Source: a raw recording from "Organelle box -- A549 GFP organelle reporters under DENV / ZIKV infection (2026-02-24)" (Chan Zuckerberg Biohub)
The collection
Live A549 human lung adenocarcinoma cells, each well carrying one GFP-tagged organelle marker, are imaged every 6 hours in two uninfected wells, one Dengue-virus-infected and one Zika-virus-infected well. With this marker there are 17 uninfected fields (wells A3, B3), 9 Dengue (C3) and 9 Zika (D3).
This movie: one field of uninfected control well A3; no virus was added. Left panel: GFP-tagged VPS35, a marker for retromer and endosomes, as the archive's maximum projection, which may not span the cells' whole depth. Right panel: the same field in label-free phase, reconstructed from brightfield, one plane only. Spinning-disk confocal, 0.352 µm per pixel. There are only 4 frames, at 0, 6, 12 and 18 h after the first; filming began a few hours after virus was added to the infected wells. Cells can move, divide or detach unseen between frames. Fluorescence is shown at gamma 0.7 with fixed contrast, so the brightest parts can saturate; bleaching, drift and focus are uncorrected. The predicted nucleus and membrane channels are not shown. Fields of one well may overlap and are not independent replicates. Nobody chose this field for what it shows.
Question the movie can serve: without infection, what do the VPS35 signal and the cells look like over 18 h, and what, if anything, changes, as a baseline for the infected wells?

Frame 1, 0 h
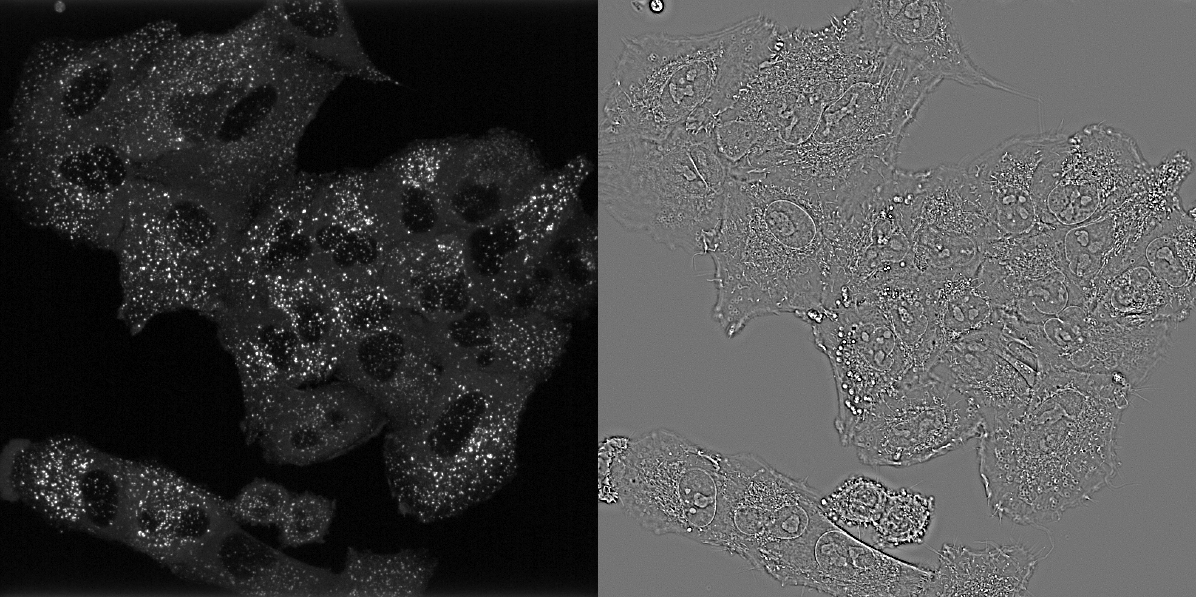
These A549 lung epithelial cells are sorting endocytosed cargo through endosomes that carry retromer. VPS35 is the scaffold of the retromer trimer, with VPS26 and VPS29. From work in other cells, the trimer is recruited from the cytosol by Rab7 and sorting nexins, and it rescues receptors and transporters from lysosomal degradation, returning them to the Golgi or plasma membrane. GFP-VPS35 should therefore show both pools, and it does: each cell holds many discrete puncta, probably endosomes or small clusters, over a dim cytosolic haze.

The haze is largely excluded from nuclei; the dots overlying them probably sit above or below, collapsed by the projection. Puncta spread through the cytoplasm but crowd beside the nucleus in several cells, as expected if microtubule motors gather endosomes there. Neighbours differ: some carry dense, bright puncta, while the broad, flat cells of the upper island have mostly finer, dimmer ones, reflecting differences in expression, endosomal load or cell thickness.

The cells are adherent, in islands with free edges and nucleoli visible in phase. Two small, compact neighbours by the lower strip may be recent daughters, though no division was seen. Dengue and Zika enter through endosomes, so this virus-free well shows how much retromer varies without them.

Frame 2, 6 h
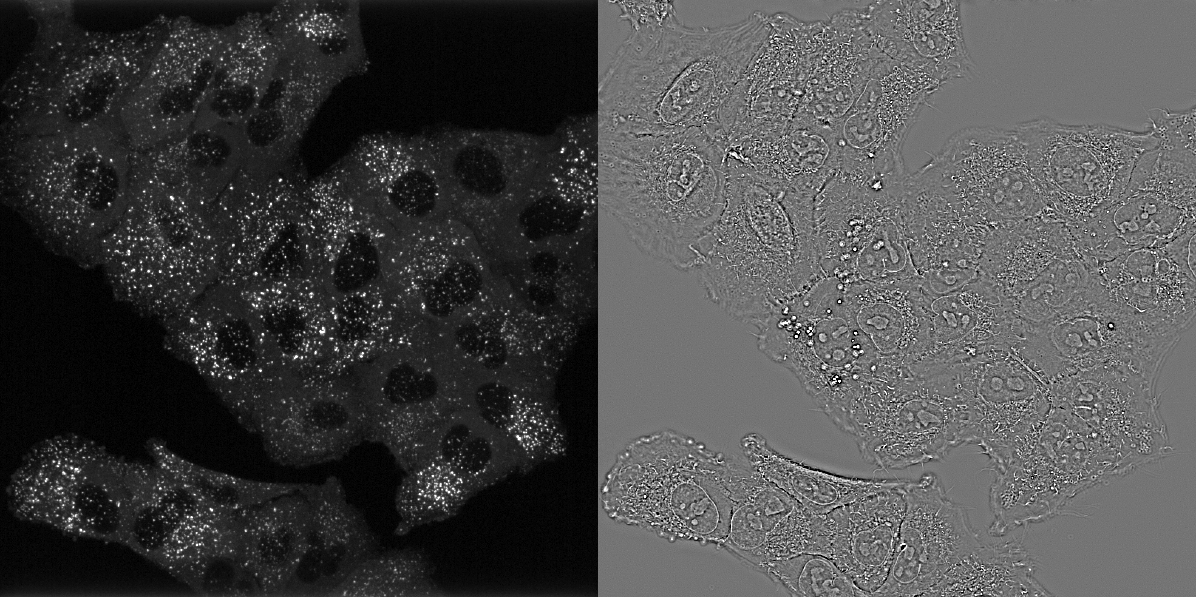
Over these 6 h the cells spread, rearranged and probably divided, while their retromer pattern stayed much the same: bright puncta, at similar density per cell-covered area, over a dim cytosolic haze that nuclei exclude. Cover rose from about 64% to 71% of the field. The central cells filled the bay in the island's lower-left margin, and the thin process of the cell at the top was withdrawn, as expected of motile epithelial cells.

The upper island now holds more, smaller nuclei. Near the lower right, where one cell had a long nucleus, two puncta-rich cells now carry dense clusters on opposite outer sides. Division sharing out a parent's endosomes would explain both, but no separating chromosomes were caught and migration could contribute. One puncta-rich cell at the lower edge of the upper island may be entering mitosis: its nucleus has lost distinct nucleoli and turned evenly granular in phase, as in prophase, though it still partly excludes the haze. The compact pair has apparently flattened into the lower strip, which fits recent daughters respreading without proving it.

Puncta crowd on one side of the nucleus in several cells, possibly because microtubules cluster endosomes there. Bright and dim neighbours persist, so uninfected cells already vary in endosome load and position.

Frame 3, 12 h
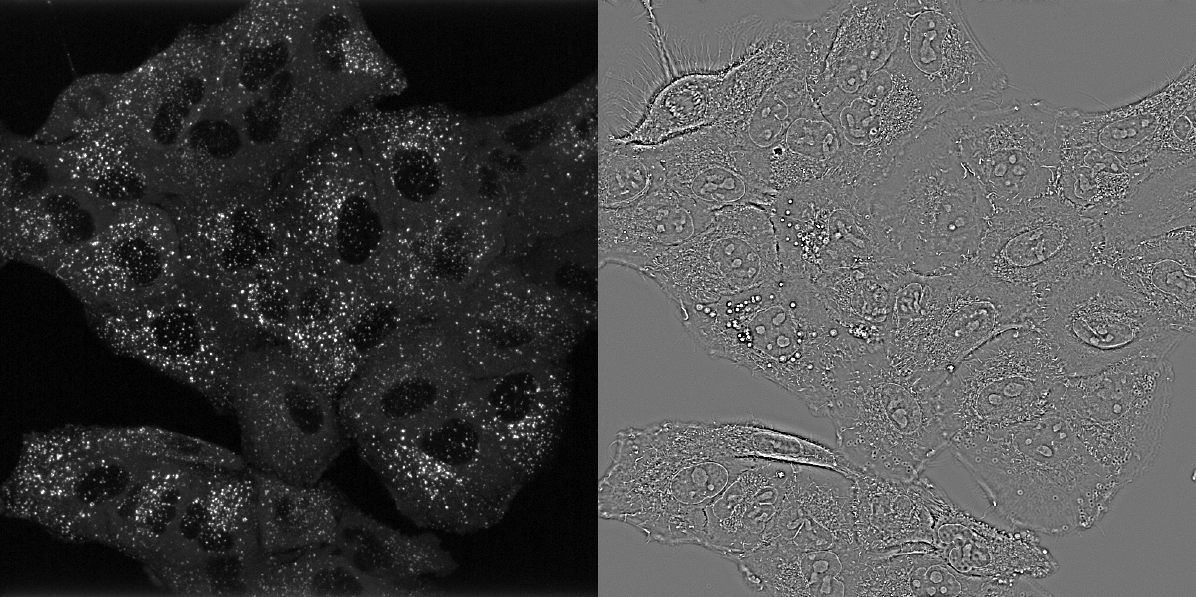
A cell in the upper left has entered mitosis, while its neighbours kept migrating and closing gaps. Part of the broad, flat sheet there has given way to open substrate and a thick, narrowed cell. Its nuclear outline and nucleoli are gone, and condensed chromosomes form a ring in phase, as in prometaphase. GFP-VPS35 haze, excluded from interphase nuclei, now fills the ring's centre and is dim only over the chromosomes, because nuclear envelope breakdown lets cytosolic protein in. The fine fibres around it are retraction fibres. In other cells these tether a rounding mitotic cell and guide its daughters as they respread [PMC7614879], so this is probably mitotic retraction rather than ordinary migration.

Elsewhere retromer still forms bright puncta over a nucleus-excluding haze, at much the same density. Cells now cover about 78% of the field: the cleft between the upper and central cells has nearly closed, and the dim cell at the island's lower margin meets the lower strip, probably by lamellipodial spreading.

The two probable daughters at the lower right, if these are the same cells, have broadened, and their dense outer clusters have loosened. Two or three central cells keep refractile granules, perhaps lipid droplets, with no obvious matching VPS35 structures.

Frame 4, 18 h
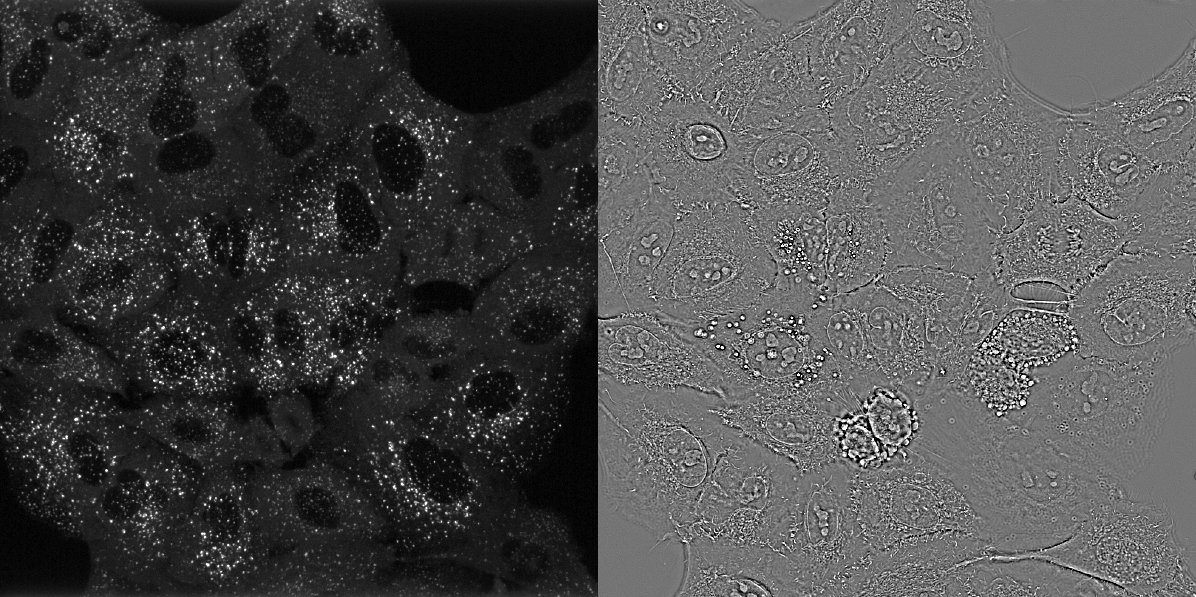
The uninfected epithelium has nearly closed into a sheet and is still dividing. Cells moved in from both sides of the large gap above the lower strip and over the bare upper-left substrate, raising cover from about 78% to 91%; small slits and outer openings remain. Migration, spreading and division together explain this, while GFP-VPS35 stayed punctate over a haze that interphase nuclei exclude.

Right of centre, beside a lens-shaped hole, one cell is in anaphase: two parallel chromosome sets stand about 10 µm apart in phase. The haze fills the space between them and is dim only over the chromosomes, and puncta lie scattered in both halves. It stays fairly flat between its neighbours.

Two compact groups are probably later stages of division. Low in the centre, a blebbed pair has smooth haze with few, weak puncta; a narrow bar without haze in the larger partner lies parallel to the cleft, as condensed chromosomes would in late cytokinesis. Apoptosis is less likely but not excluded. The two-lobed granular mass below the hole resembles recent daughters: each lobe has a small nucleus and fine puncta on the side away from its sister.

Near the centre, two closely apposed nuclei have puncta on opposite outer sides, and refractile granules lie beside both, as if one granule-bearing cell had divided. Infected wells must be judged against this mitotic rounding, blebbing and crowding.

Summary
Retromer sorts cargo on endosomes; in other cells, Rab7 and sorting nexin 3 recruit it from the cytosol [PMC6031384], and it returns receptors to the Golgi or plasma membrane. Throughout, GFP-VPS35 showed both expected pools: many puncta, probably endosomes, over a dim haze that interphase nuclei excluded.

At 0 h the A549 cells formed islands covering about 64% of the field. By 6 h (71%) the central cells had spread into one margin, the compact pair had apparently joined the lower strip, and the upper island held more, smaller nuclei, suggesting division; one other nucleus looked like prophase. By 12 h (78%) an upper-left cell was in mitosis, with a chromosome ring, haze in the former nuclear space and retraction fibres. By 18 h (91%) cells had closed the large lower gap. One cell was in anaphase; a blebbed pair was probably finishing cytokinesis, and a two-lobed granular mass was probably recent daughters.

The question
The movie answers this partly. Without virus, VPS35 stays punctate over a nucleus-excluding haze in interphase cells, with lasting cell-to-cell differences in punctum density, brightness and position. Detected puncta stay at about 70 to 76 per 1,000 µm² of covered area, and their typical size and the haze change little. I see no field-wide collapse, dispersal or large enlargement, though saturation and uncorrected bleaching could hide modest changes. The clear change is in the cells: they spread, rearrange, divide and crowd. Mitosis is the main local exception to the VPS35 pattern, because haze then enters the former nuclear space. Rounded, fibre-tethered, blebbed or granular cells, and haze inside a former nucleus, therefore do not alone indicate infection; check for condensed chromosomes first. One field with six-hour gaps cannot give rates or show how far other wells vary.

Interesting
1. Paired nuclei carry puncta on opposite outer sides (lower right at 6 h, centre at 18 h), as do the granular 18 h lobes. Yet the anaphase cell's puncta are scattered through both halves, without an obvious cluster at either pole. The outer clusters may therefore form after chromosome separation, as new microtubule arrays gather endosomes. Confidence is low: these are different cells in single frames. Five-minute imaging with histone and centrosome markers would test it.

2. A few central cells hold refractile granules in all frames, apparently persisting in the same cells or their descendants, without obvious VPS35 rings. They could be lipid droplets, lamellar bodies or swollen lysosomes. Persistence is fairly sure; identity is not. Stain with BODIPY, LysoTracker and LAMP1, and check VPS35 in thin optical sections.

3. Puncta look weaker in dividing cells: faint and scattered in anaphase, few in the blebbed pair, yet the compact 0 h pair has as many per area as its neighbours, only fewer bright ones. In other cells, endosomes disperse on entering mitosis [PMC4756281]. Retromer might also partly leave membranes then, or these cells may express less GFP or lie partly outside the projection. Confidence is low. Full-depth, frequent imaging with histone and total-GFP measurement would separate these.

